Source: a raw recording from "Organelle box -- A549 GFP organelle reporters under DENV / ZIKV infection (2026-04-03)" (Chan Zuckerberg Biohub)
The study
Live A549 human lung adenocarcinoma cells, each well carrying one GFP-tagged organelle marker, were imaged in 3D every 6 h on a spinning-disk confocal under four conditions: two uninfected replicate wells, dengue virus and Zika virus. The collection allows organelles to be compared with and without infection.

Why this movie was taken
It is one of 18 uninfected control fields for the LAMP1 marker (this one from well A1); 8 dengue and 9 Zika fields share its layout and contrast. Left panel: GFP-tagged LAMP1, a lysosome marker, as a maximum projection that may not span the cells' whole depth, shown in grey with gamma 0.7; the brightest parts can saturate. Right panel: label-free phase of the same field, one plane, reconstructed from brightfield. Four frames at 0, 6, 12 and 18 h after the first; 0.352 µm per pixel. No virus was added to this well. Cells can move, divide or detach unseen between frames, so following individuals is uncertain. Bleaching, drift and focus are not corrected. The field was not chosen for any event, and fields of one well may overlap.

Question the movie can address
In uninfected cells, how do the amount and distribution of LAMP1 signal, and the cells' number, shape and arrangement, compare across the four time points, and does anything change?

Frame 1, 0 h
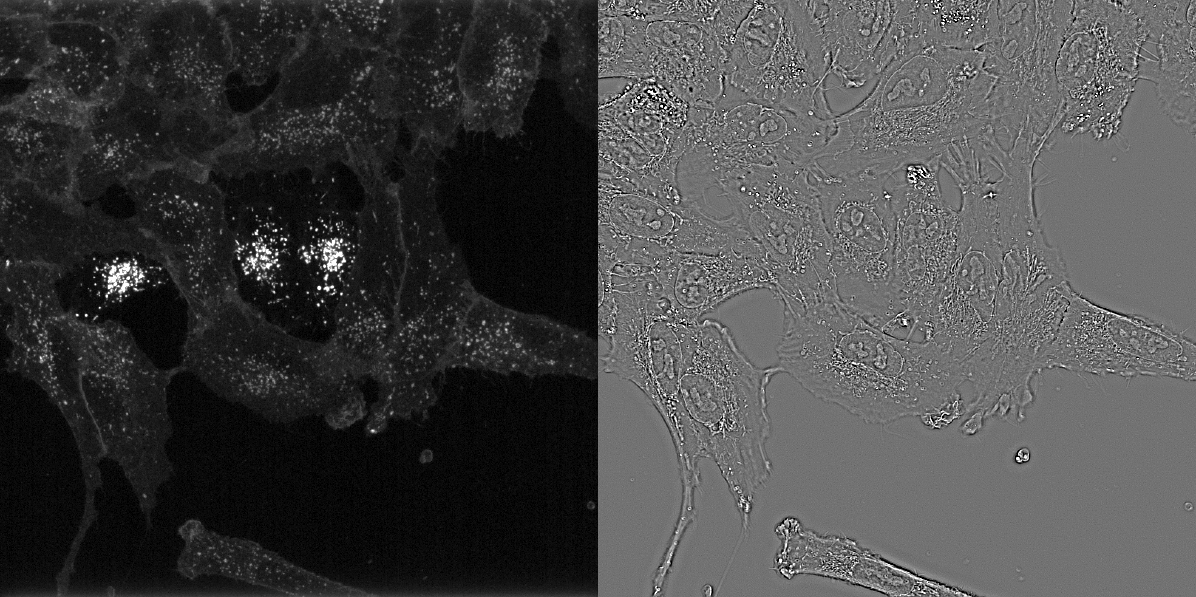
These A549 lung adenocarcinoma cells carry GFP-tagged LAMP1, a heavily glycosylated membrane protein of late endosomes and lysosomes. It is known that new LAMP1 leaves the Golgi and reaches lysosomes directly or by way of the plasma membrane, where endocytosis retrieves it. Microtubule motors then move lysosomes between the cell centre and the periphery, and their position responds to nutrients and stress. With no virus added, this field tests how much that system changes simply as cells grow and migrate, a baseline for the dengue and Zika fields.

At the start, the cells form a patchy sheet with a free margin bordering bare substrate. They look healthy: well spread, with clear nuclei and nucleoli, and some send out long tails or ruffled edges.

The LAMP1 signal divides them into two types. Most cells carry modest, scattered puncta, often denser near the nucleus, over a faint haze that outlines edges and contacts, suggesting some LAMP1 at the surface. Three cells instead pack very bright puncta into juxtanuclear clusters and almost lack the haze, so they look like gaps although phase shows cell bodies there. They probably differ in reporter expression or trafficking; the adjacent pair could be sisters. Saturation hides how much brighter their lysosomes are.

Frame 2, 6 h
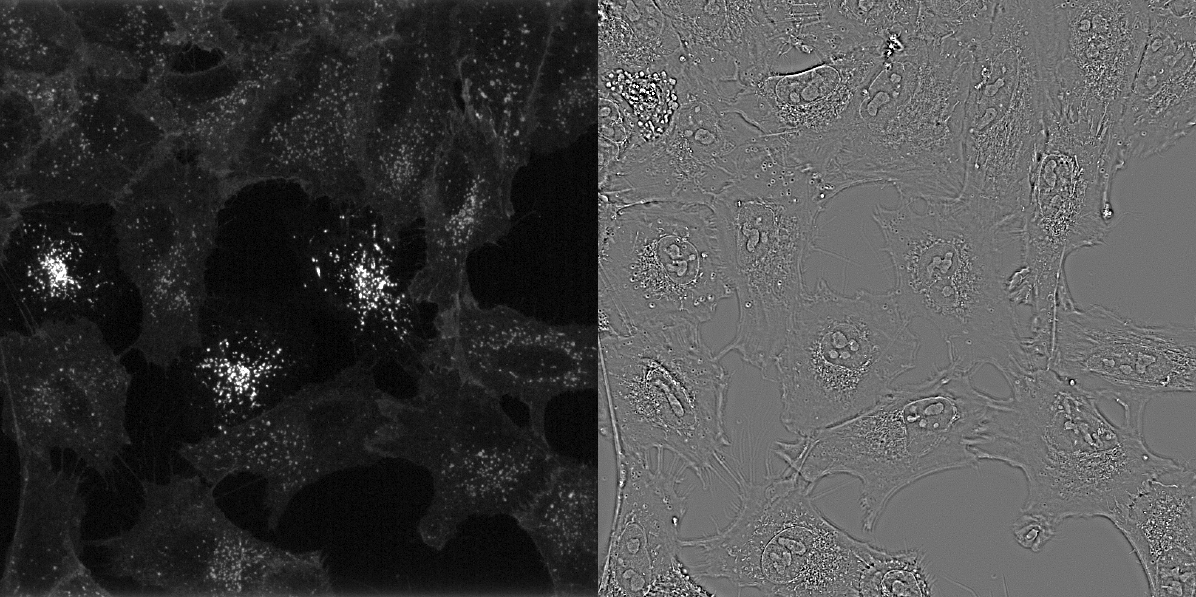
The cells are dispersing into open substrate while their lysosomes keep the same scattered layout. Bare substrate has fallen from roughly a third of the field to about a fifth, mostly because well-spread cells now occupy the lower area that was nearly empty at 0 h. Gaps have meanwhile opened in the middle of the former sheet. Thin fibres trail from cells at the lower left, probably retraction fibres left as edges pulled back. This fits A549 cells' loose, motile habit, although six hours hides the routes, and arrivals from outside the field or divisions could contribute.

Three cells with very bright LAMP1 remain, probably the same ones. If so, the adjacent pair has separated, one nucleus moving about 40 µm and the other about 15 µm. Each cell kept its bright lysosomes and near-absent haze, which favours a lasting difference in reporter expression or trafficking. Both of the separated cells' juxtanuclear clusters look looser, most clearly in the right-hand cell, where many outlying puncta are elongated, perhaps from tubulation or movement during imaging. Other cells retain modest, scattered puncta, somewhat fainter than at 0 h, with no general lysosomal clustering or swelling.

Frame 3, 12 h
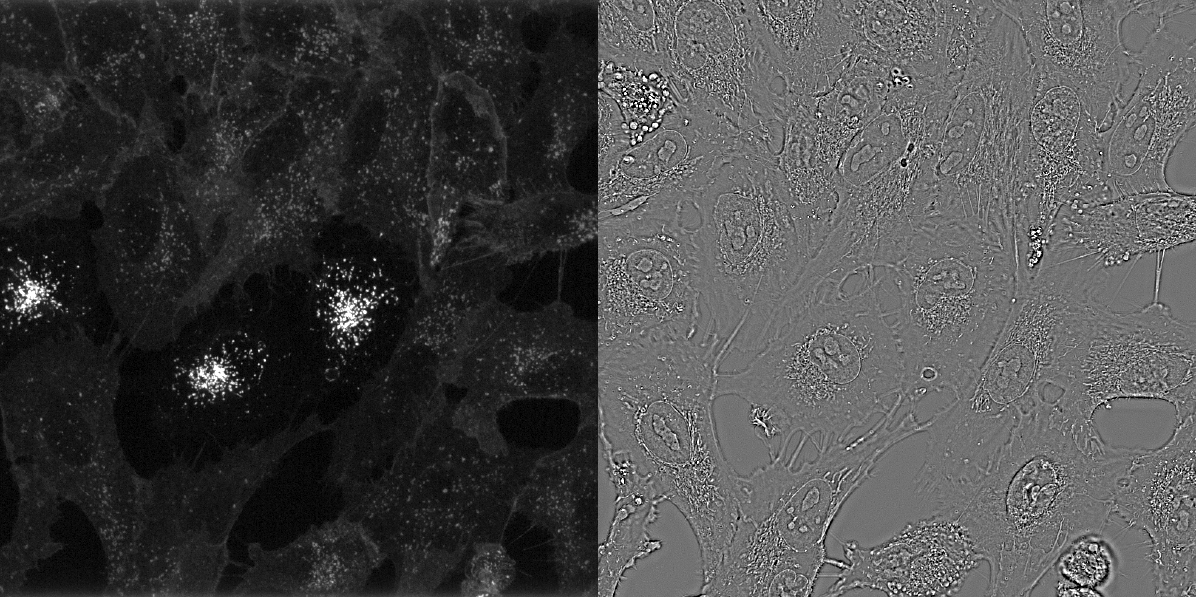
The cells keep spreading, and the sheet is closing. The gaps that opened through the middle by 6 h have largely gone, cells have covered most of the bare area at the right, and only about 7% of the field is still open, mainly lower down. Phase shows broad, thin lamellae in the middle, including those of the bright-LAMP1 cells, whose lack of haze still makes covered substrate look empty. At the lower border a rounded, granular cell about 18 µm across meets a second rounded body at a cleft, with fine fibres still tying it to the substrate and neighbours. A late division would look like this, but the border cuts the pair and no chromosomes are marked, so two detaching or dying cells remain possible.

The three bright cells have probably moved only about 5 to 13 µm each and keep their phenotype. The clusters of the central and right-hand cells are tighter again, the central one with an arc of puncta beside it, so the looser state at 6 h was probably ordinary lysosome redistribution. A faint LAMP1 ring near the right-hand bright cell matches a round body in phase, perhaps a large vacuole or a shed membrane fragment. Elsewhere puncta stay scattered but are fainter again, while the haze has changed little. That could mean less LAMP1 per lysosome, lysosomes spread thinner as cells flatten, slight defocus or bleaching.

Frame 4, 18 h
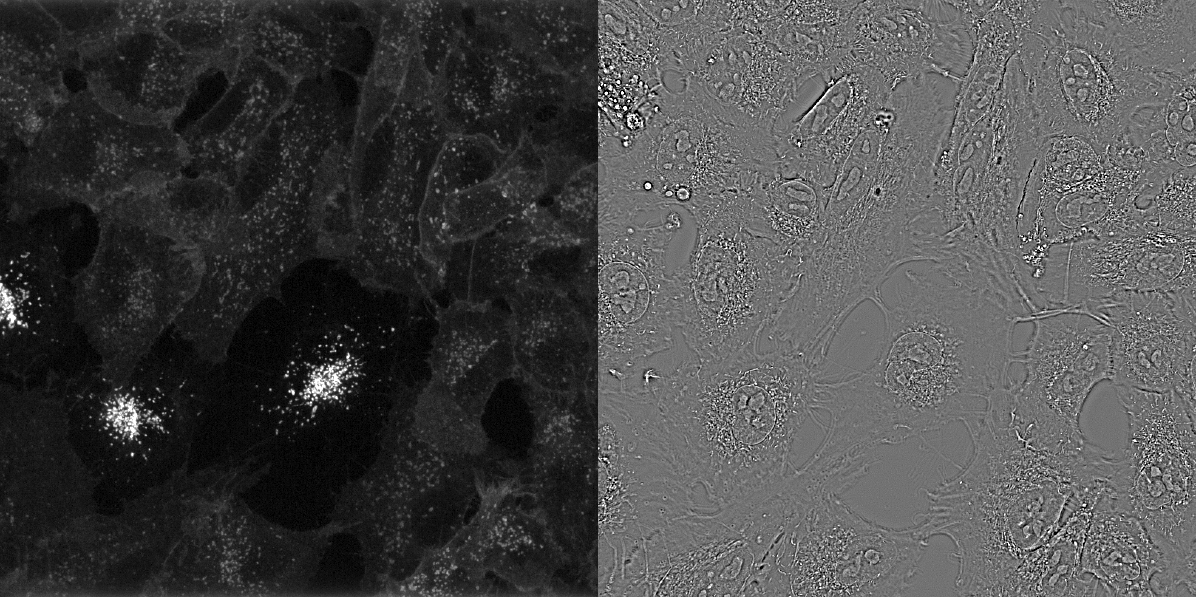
The cells are still migrating and reshuffling in a nearly closed sheet, and lysosome position appears to go with the direction of movement. The nucleus of the central bright-LAMP1 cell has probably moved about 35 µm, that of its right-hand neighbour nearly 30 µm, and the left cell is leaving the field. In all three, the lysosome cluster lies on the side of the nucleus toward which the cell moved, and it already lay on that side at 12 h, before the move. In other cells autophagic organelles, autolysosomes included, also gather in front of the nucleus during directed migration (PMC8534269). Lysosomes often gather near the centrosome, which in many migrating cells sits ahead of the nucleus; that is a plausible cause, but no centrosome is marked.

As the central cell moved off, bare substrate opened between it and its neighbour, bordered by concave, fibre-linked edges that suggest tension. The opening below them persists from 12 h, while others near the lower border filled, so total bare area changed little. The rounded pair at the lower border is gone. Two adjoining flat cells lie near its site, both with coarse, comparatively bright LAMP1 puncta, beside a neighbour that was already flat at 12 h. That favours division, though cells could have moved in.

Elsewhere LAMP1 stays scattered. The puncta have not regained their 0 h brightness: the brightest are roughly a third dimmer, levelling off since 12 h, while the haze is unchanged. Bleaching, focus and real loss cannot be separated here. Over 18 h, cell arrangement changed far more than lysosome layout.

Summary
LAMP1 travels through the Golgi and endosomes to lysosomes, and microtubule motors set where those lysosomes sit. In these uninfected A549 cells that system kept its scattered layout while the cells moved and filled the substrate. At 0 h a patchy sheet left about a third of the field bare. By 6 h cells had occupied much of the lower bare area, and gaps had opened in the middle. By 12 h thin lamellae had closed most of these and cells had covered much of the right side. At 18 h about 6% was bare, although a new gap opened beside a departing cell. Two rounded bodies meeting at a cleft at 12 h were gone at 18 h, with two adjoining flat cells near their site, so division is likely but was not seen.

Most cells kept modest, scattered LAMP1 puncta over a faint haze that may include surface protein. The puncta grew fainter up to 12 h and did not recover, while the haze held steady. Three cells, probably the same individuals throughout, kept saturated juxtanuclear clusters with almost no haze. Their clusters loosened or tightened and shifted around the nucleus, while the cells moved up to roughly 40 µm in six hours.

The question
The movie answers partly. Arrangement clearly changed: bare substrate fell from about 36% to 19%, 7% and 6% of the field, and cells changed shape as they spread. Nuclei counted by eye rose from about 20 to about 30, but cells crossing the borders prevent attributing this to division alone.

LAMP1 distribution showed no field-wide clustering, dispersal or swelling in any frame. Outside the three bright cells the brightest puncta lost roughly a third of their signal by 12 to 18 h. Three other control fields, two wells in all, and one Zika field dimmed similarly, so this alone should not be read as an effect of infection. Bleaching, slight defocus, flattening and real loss of LAMP1 remain possible; the steady haze argues against simple uniform bleaching unless new protein replaced it. Total amount is unresolved. Bright cells differ from the rest more than any cell changed over time, so infected fields should be compared cell by cell and with controls of the same hour.

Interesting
1. Three cells combine very bright lysosomes with little haze in all frames, and similar bright, dark-bodied cells occur in another field of this well. Higher expression alone should not remove haze, so different trafficking or a different reporter product is possible. The phenotype is clear; its cause is a guess. Surface LAMP1 staining without permeabilization, total LAMP1 blots of sorted clones and reporter sequencing would test it.

2. Lysosomes in these three cells usually lie on the side of the nucleus toward which the cell next moves, although the left cell at 0 h is an exception. Centrosome position could explain this; other cells also polarize autolysosomes to the front of the nucleus (PMC8534269). Confidence is low to moderate with three cells. Imaging every few minutes with centrosome and nuclear markers would show whether repositioning precedes turning.

3. A cell at the upper left, probably one individual, is granular at 0 h and packed with coarse, micrometre-sized phase granules from 6 h on. Its LAMP1 haze is brighter than most cells' and it holds some clustered puncta, but the granules do not stand out as bright LAMP1 bodies. They could be lipid droplets, vacuoles or signs of stress. Identity is uncertain, and the phase plane may miss structures in the projection. Lipid-droplet, acidity and viability dyes would distinguish these.

